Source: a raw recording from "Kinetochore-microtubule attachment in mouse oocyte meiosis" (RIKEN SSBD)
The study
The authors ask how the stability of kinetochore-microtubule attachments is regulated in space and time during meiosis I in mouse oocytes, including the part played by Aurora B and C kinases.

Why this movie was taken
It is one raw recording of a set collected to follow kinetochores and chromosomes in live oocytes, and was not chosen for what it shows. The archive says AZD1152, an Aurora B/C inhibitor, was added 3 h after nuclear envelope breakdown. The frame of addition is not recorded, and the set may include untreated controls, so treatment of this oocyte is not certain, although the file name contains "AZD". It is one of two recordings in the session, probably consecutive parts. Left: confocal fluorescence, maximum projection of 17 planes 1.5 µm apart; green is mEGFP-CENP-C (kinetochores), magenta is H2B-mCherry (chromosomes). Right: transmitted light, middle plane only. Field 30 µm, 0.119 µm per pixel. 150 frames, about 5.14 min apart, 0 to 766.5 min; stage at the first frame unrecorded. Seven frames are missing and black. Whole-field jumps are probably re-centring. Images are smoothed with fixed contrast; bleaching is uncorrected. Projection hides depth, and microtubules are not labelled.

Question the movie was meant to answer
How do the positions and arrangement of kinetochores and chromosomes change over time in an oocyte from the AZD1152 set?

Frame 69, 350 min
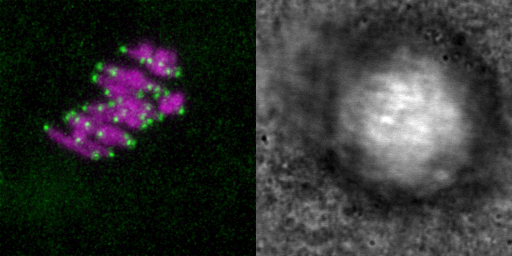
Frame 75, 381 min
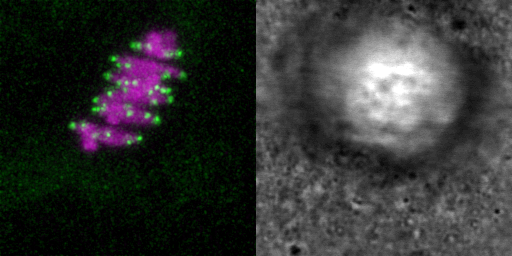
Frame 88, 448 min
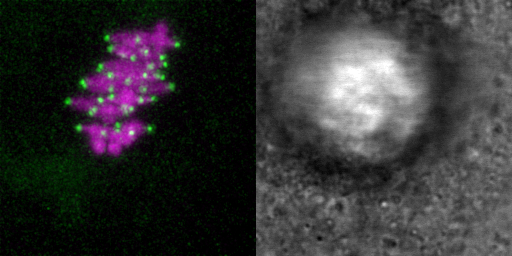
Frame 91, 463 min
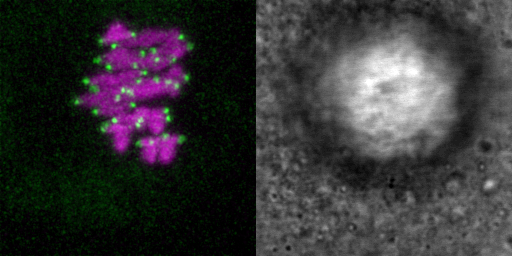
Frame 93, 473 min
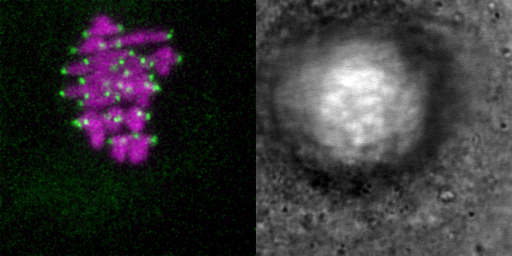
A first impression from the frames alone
Off-centre bivalents dwell for tens of minutes, then return to the plate within one or two frames. Seen: several slips look asymmetric in time. A rounded bivalent juts out from about 319 to 355 min and is flush by 360. A thin one is extended from 391 to 427 min and gone by 437. A CENP-C tip stays poleward until 494 min and is flush by 504. A long rim bivalent leads poleward until 751 min and is level by 756. Established: Aurora B/C activity destabilises attachments, and opposing pulls recentre bi-oriented chromosomes. Inference: a long dwell followed by a fast return resembles release of an over-stable attachment and elastic recoil, rather than smooth oscillation. If treatment were confirmed, this could be a signature of slowed but not abolished correction. Limits: the 5 min sampling barely resolves the returns, rolling can hide a bivalent suddenly, and I chose these events after seeing them. The rim bivalent's return at 638-664 min was slower, so the pattern is not universal.

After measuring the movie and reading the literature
Chromosome slips are real, snap-back is not shown
In this one mouse egg cell, paired chromosomes do slide off the middle of the dividing apparatus and come back, but in neither of the two examples where both the departure and the return could be measured was the return clearly faster than the departure, and one of the four examples is two different chromosomes seen one after the other.

The deciding tests could not be run. Separating recoil from oscillation needs 3D tracks of both kinetochores, faster sampling and an untreated metaphase; none is available, and the three other movies contain no settled plate. A blind test of all tracked kinetochores showed no asymmetry but failed its own positive control, so it decides nothing. What follows rests on four hand-measured events in one oocyte.

Seen: bivalents do slide along the spindle axis so that one kinetochore leads its face for several frames, in 4 of 4 named events. The claim was more specific: a dwell of tens of minutes, then a return in one or two frames. Of the two events with both onset and return visible, neither shows a clearly faster return. The thin bivalent (event 2) goes out 3.0 µm in three frames, partly relaxes, re-extends and retracts 3.0 µm over four. The tip in event 3 does dwell about 30 min, but it also jumped out within a frame and came back over three. Across five reference frames the largest outward step exceeds or about equals the largest inward step in most cases; in one reference for each event the inward step is slightly larger. Event 1 is not one bivalent: the face is nearly flush at f65, a different bivalent leads at f66, and its "return" is overlap, with the tip still 2.2 µm ahead of the face.

Against this reading, event 4 ends with a 1.4 µm one-frame step, and its largest step is inward in four of five references. Its onset lies behind black frames, a similar drop came three frames earlier, and a neighbour leads one frame later. All these steps are only one to two times the frame-to-frame scatter, so equal speeds are not proved either.

The projection could have produced part of the pattern. The plate axis turns about 16 degrees in event 1 and 27 around the rim event, where the bivalent looks recentred although its axial position barely changes. Overlap explains event 1's sudden disappearance.

The likeliest account, by inference, is ordinary oscillation in a long metaphase seen through a rolling projection. Oscillation in mouse oocytes is stated in PMC12457643 and reviewed generally in PMC8470601; nothing measured here goes clearly beyond it. The drug link, attachment state and recoil are untested. The source's full text was not available; its abstract does not mention excursion kinetics.

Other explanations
(a) Elastic recoil after release of an over-stable attachment under AZD1152. For: the dwell in event 3, the inward last step of event 4. Against: 0 of 2 complete events shows a clearly faster return; onset is also fast. Untested: treatment, microtubules, control. About 5%.
(b) Rolling or tilting of the plate as the main cause of the apparent protrusions. For: the axis turns about 16 degrees over f61-71 and 27 degrees over f124-133; the appearance changes at f99-101; the rim bivalent at 638-664 min looks recentred while its axial position hardly changes. Against: in events 2 and 3 tips move relative to neighbours and with a fixed axis too. About 20% as the main cause; contributes more often.
(c) Projection overlap and identity swap: seen in event 1 (1 of 4), part of the best explanation.
(d) Bleaching, saturation, duplicated or spliced frames: no duplicates, little saturation; would not move one tip relative to others. Under 1%.

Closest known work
Nearest opened: PMC12457643 (passages), same group; it states that chromosome oscillations in acentrosomal oocytes are more pronounced in the inner spindle equator, citing Takenouchi 2024. Same: bivalents moving about the equator. Different: the passages seen give no dwell/return asymmetry and no Aurora inhibition. What would be left as new is only that asymmetry, and it is not shown here.
PMC8470601 (opened, passages): review; oscillation is widely seen in mitosis and meiosis and driven by K-fibre pulling.
PMC7363986 (opened, passages): vitrified oocytes; summarises the source's AZD result; no excursion kinetics in the passages.
PMC3653364 (PtK1 oscillation model): not in the open collection, not read.
PMC13121783: abstract only; simulation of error correction with and without Aurora B.

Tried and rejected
Blind tracking of all CENP-C spots. A first version with an unsmoothed plate edge gave skew -0.36 (p 0.014, in the direction of the claim); common-mode edge jumps were suspected, and after smoothing the edge it was -0.11 with an interval spanning 0 and near 0 on re-run. An idealised simulation suggested high power, but planting sawtooth tracks in the real spot field showed the pipeline cannot recover them, so none of these is used. "Local excess" over neighbours was dropped at the rim, where neighbours exist on one side only; note that by that measure event 2's tip never returns. Tests needed but not possible: 3D tracking of both kinetochores, faster sampling, an untreated metaphase control.

